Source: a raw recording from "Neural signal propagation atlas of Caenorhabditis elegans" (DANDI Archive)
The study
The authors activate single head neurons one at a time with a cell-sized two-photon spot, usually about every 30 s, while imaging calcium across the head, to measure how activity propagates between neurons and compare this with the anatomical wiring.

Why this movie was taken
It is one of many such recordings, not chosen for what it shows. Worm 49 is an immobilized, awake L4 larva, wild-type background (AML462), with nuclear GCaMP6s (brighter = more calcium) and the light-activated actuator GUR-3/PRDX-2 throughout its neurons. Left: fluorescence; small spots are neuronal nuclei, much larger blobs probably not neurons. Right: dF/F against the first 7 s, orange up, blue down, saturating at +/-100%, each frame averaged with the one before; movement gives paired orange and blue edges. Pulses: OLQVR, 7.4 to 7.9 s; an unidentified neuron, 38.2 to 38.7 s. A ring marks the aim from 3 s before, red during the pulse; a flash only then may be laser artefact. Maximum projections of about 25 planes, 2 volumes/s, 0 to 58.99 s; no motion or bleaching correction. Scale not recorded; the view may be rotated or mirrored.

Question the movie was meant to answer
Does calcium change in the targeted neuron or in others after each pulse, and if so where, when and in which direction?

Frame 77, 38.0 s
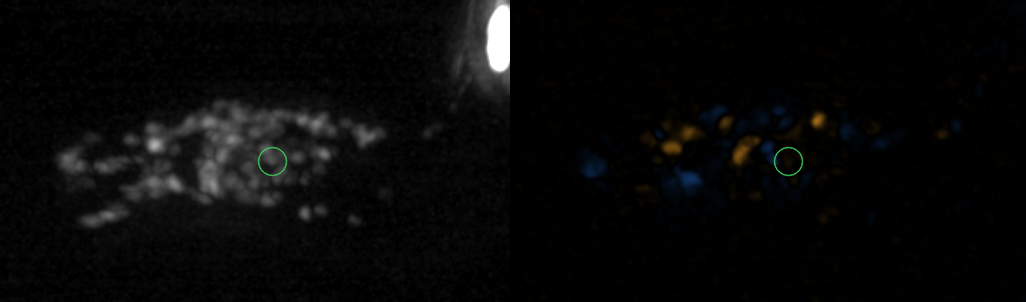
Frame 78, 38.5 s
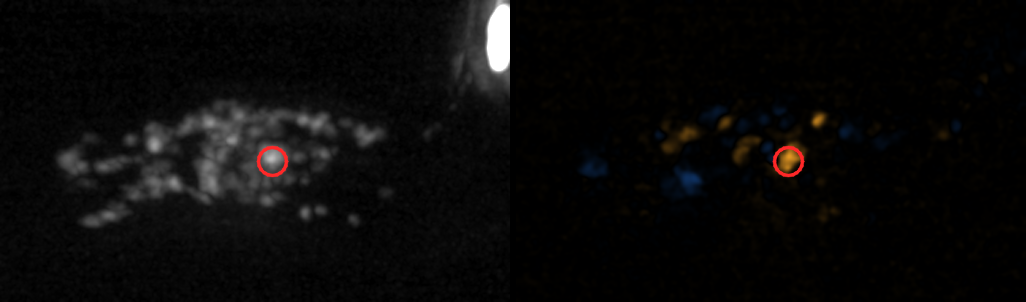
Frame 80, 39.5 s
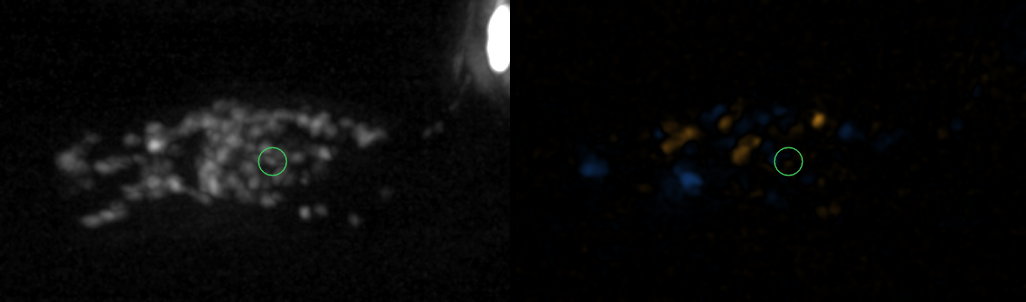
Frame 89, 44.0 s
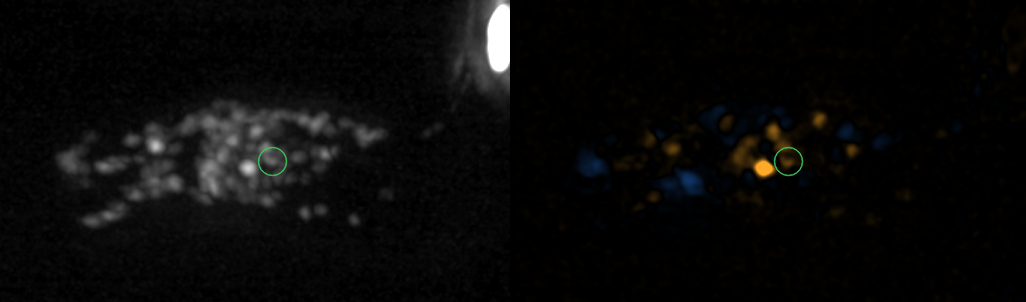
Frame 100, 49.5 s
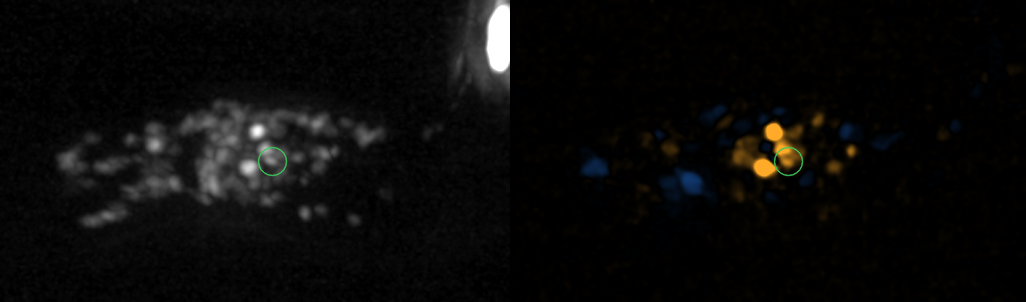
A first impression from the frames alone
A neighbour fires first and hardest, while the aimed neuron rises about 2 s later and more weakly. Seen: the target's flash is gone by 39.5 s. The neighbour rises faintly by about 40.5 s and saturates by 43 s, while the target rises clearly only from about 42.5 s. The neighbour's roughly 2 s delay resembles the 2 to 2.5 s delay of OLQVR's rise after its own pulse. Inference: the neighbour may have been the directly activated cell and the target a follower, or a weak, buried depolarization in the target was amplified by a strong partner.

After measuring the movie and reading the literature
Aimed neuron rises late in a local cascade
After one laser pulse on one worm head neuron, a dim nearby cell brightened almost at once, another neighbour brightened strongly over the next few seconds, and the aimed spot reached half of its own smaller rise about three seconds after that neighbour; why is untested.

Three tests this claim needs could not be run: depth-resolved traces, cell identities, and repeat pulses on each cell. What follows is one pulse in one worm, seen in maximum projections.

The finding says that a neighbour fires first and hardest and the aimed neuron follows about 2 s later. Hardest holds; first does not. The neighbour reaches half of its own peak at 4.1 s after pulse start and the aimed spot at 7.3 s, and the order holds in all 50 target discs tried, which overlap. Drift is at most half a pixel.

The start of the rise is less secure. A straight-line fit puts the lower part of the target level with the neighbour, and the target's 10% time ranges from 2.3 to 5.3 s with the disc. The projection matters: a target rising exactly with the neighbour, hidden under a brighter layer, would appear delayed at 10 and 20%, but would reach half-rise by 4.8 s. The half-rise lag therefore survives; the 2 s onset lag may be partly projection.

A dim nucleus precedes both. It brightens in the pulse frame and decays, outside its null, although its onset interval reaches before the pulse and it varied earlier. The strong neighbour is one of several nuclei that rise over the next seconds, with the target and its touching nucleus among the last.

Whether the laser hit the target is inferred. A band in the aimed nucleus darkens after the flash while the part beside it does not. I read this as bleaching. A held-out test supports it here, but none of the other nine pulses passes the same test.

A late aimed cell is usual: eight other targets reach half-rise at 3.3 to 9.0 s. In three of eight some other nucleus reached half-rise earlier, but only one case is a strong adjacent cell and its lead nearly vanishes with a larger target disc. Outside the main movie, large rises are not significantly tied to pulses.

My preferred account, at about 45%, is a slowly driven target in a local group whose stronger members show calcium sooner. A hit on the early dim cell, a group-wide switch independent of the target, and projection effects remain. Coupling, cause and direction are untested.

The nearest paper I opened is the source, PMC10632145, which reports that most neighbours do not respond and that downstream responses vary. What is left is a single example of a stronger neighbour ahead of the aimed cell: a caution about reading cause from calcium order, not a mechanism.

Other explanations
1. Another cell was hit (off-target or wrong depth) and the aimed cell follows. About 25%. For: E rises in the pulse frame, before N and the target. Against: E is about 22-23 px from the flash centre, over one ring radius; E's onset interval reaches before the pulse; the band is in the aimed nucleus. N as the hit cell, the reader's version, is less likely than E because E precedes N.
2. A spontaneous or pulse-triggered switch of a group, independent of the target's activation. About 20%. For: scattered nuclei rise together; across movies large rises are not well tied to pulses. Within 7 s of a pulse I count 9 of 15 (3.9 expected, p=0.006), but this main-movie event supplied four of them and was picked beforehand; without the main movie 4 of 10 (2.6 expected, p=0.26). Against: no such step earlier in this clip. No cell is identified.
3. Order made by projection, blur or scaling. About 10%. Masking can delay the target's early rise, blur is not negligible at 42.5-44 s; neither reaches the measured half-rise.

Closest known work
PMC10632145 (opened, passages): nearest. Same data and method; some close neighbours respond and downstream responses vary in shape. What is left: one event in which a stronger neighbour reaches half-rise before the aimed cell.
PMC11228852, TWISP (opened, passages): same actuator and worm design; GUR-3 transients have odour-like rise and fall times and soma light suffices. No neighbour order found.
PMC13661047 (not opened, abstract opening): clusters of co-active head neurons, including an AVA cluster; relevant to rival 2 only.

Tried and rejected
- Drift: at most 0.5 px.
- Brightness-only lead: traces scaled to own peak still differ, in 50 of 50 target discs.
- Full masking by the projection: half-rise reaches only 4.8 s in simulation.
- My earlier statement that this target is the slowest that rose: wrong; VB2 reaches half-rise at 9.0 s.
- My earlier reading of 256 as a firm repeat: depends on the disc.
- The band as a general mark of a hit: 0 of 9 other pulses beat the null; those nulls include movement and real calcium falls, so this is weak evidence either way. An earlier any-pixel test was marginal in this target (-8.6, null -8.3).
- Pulse-locking of large rises in the other movies: not shown (4 of 10, p=0.26).

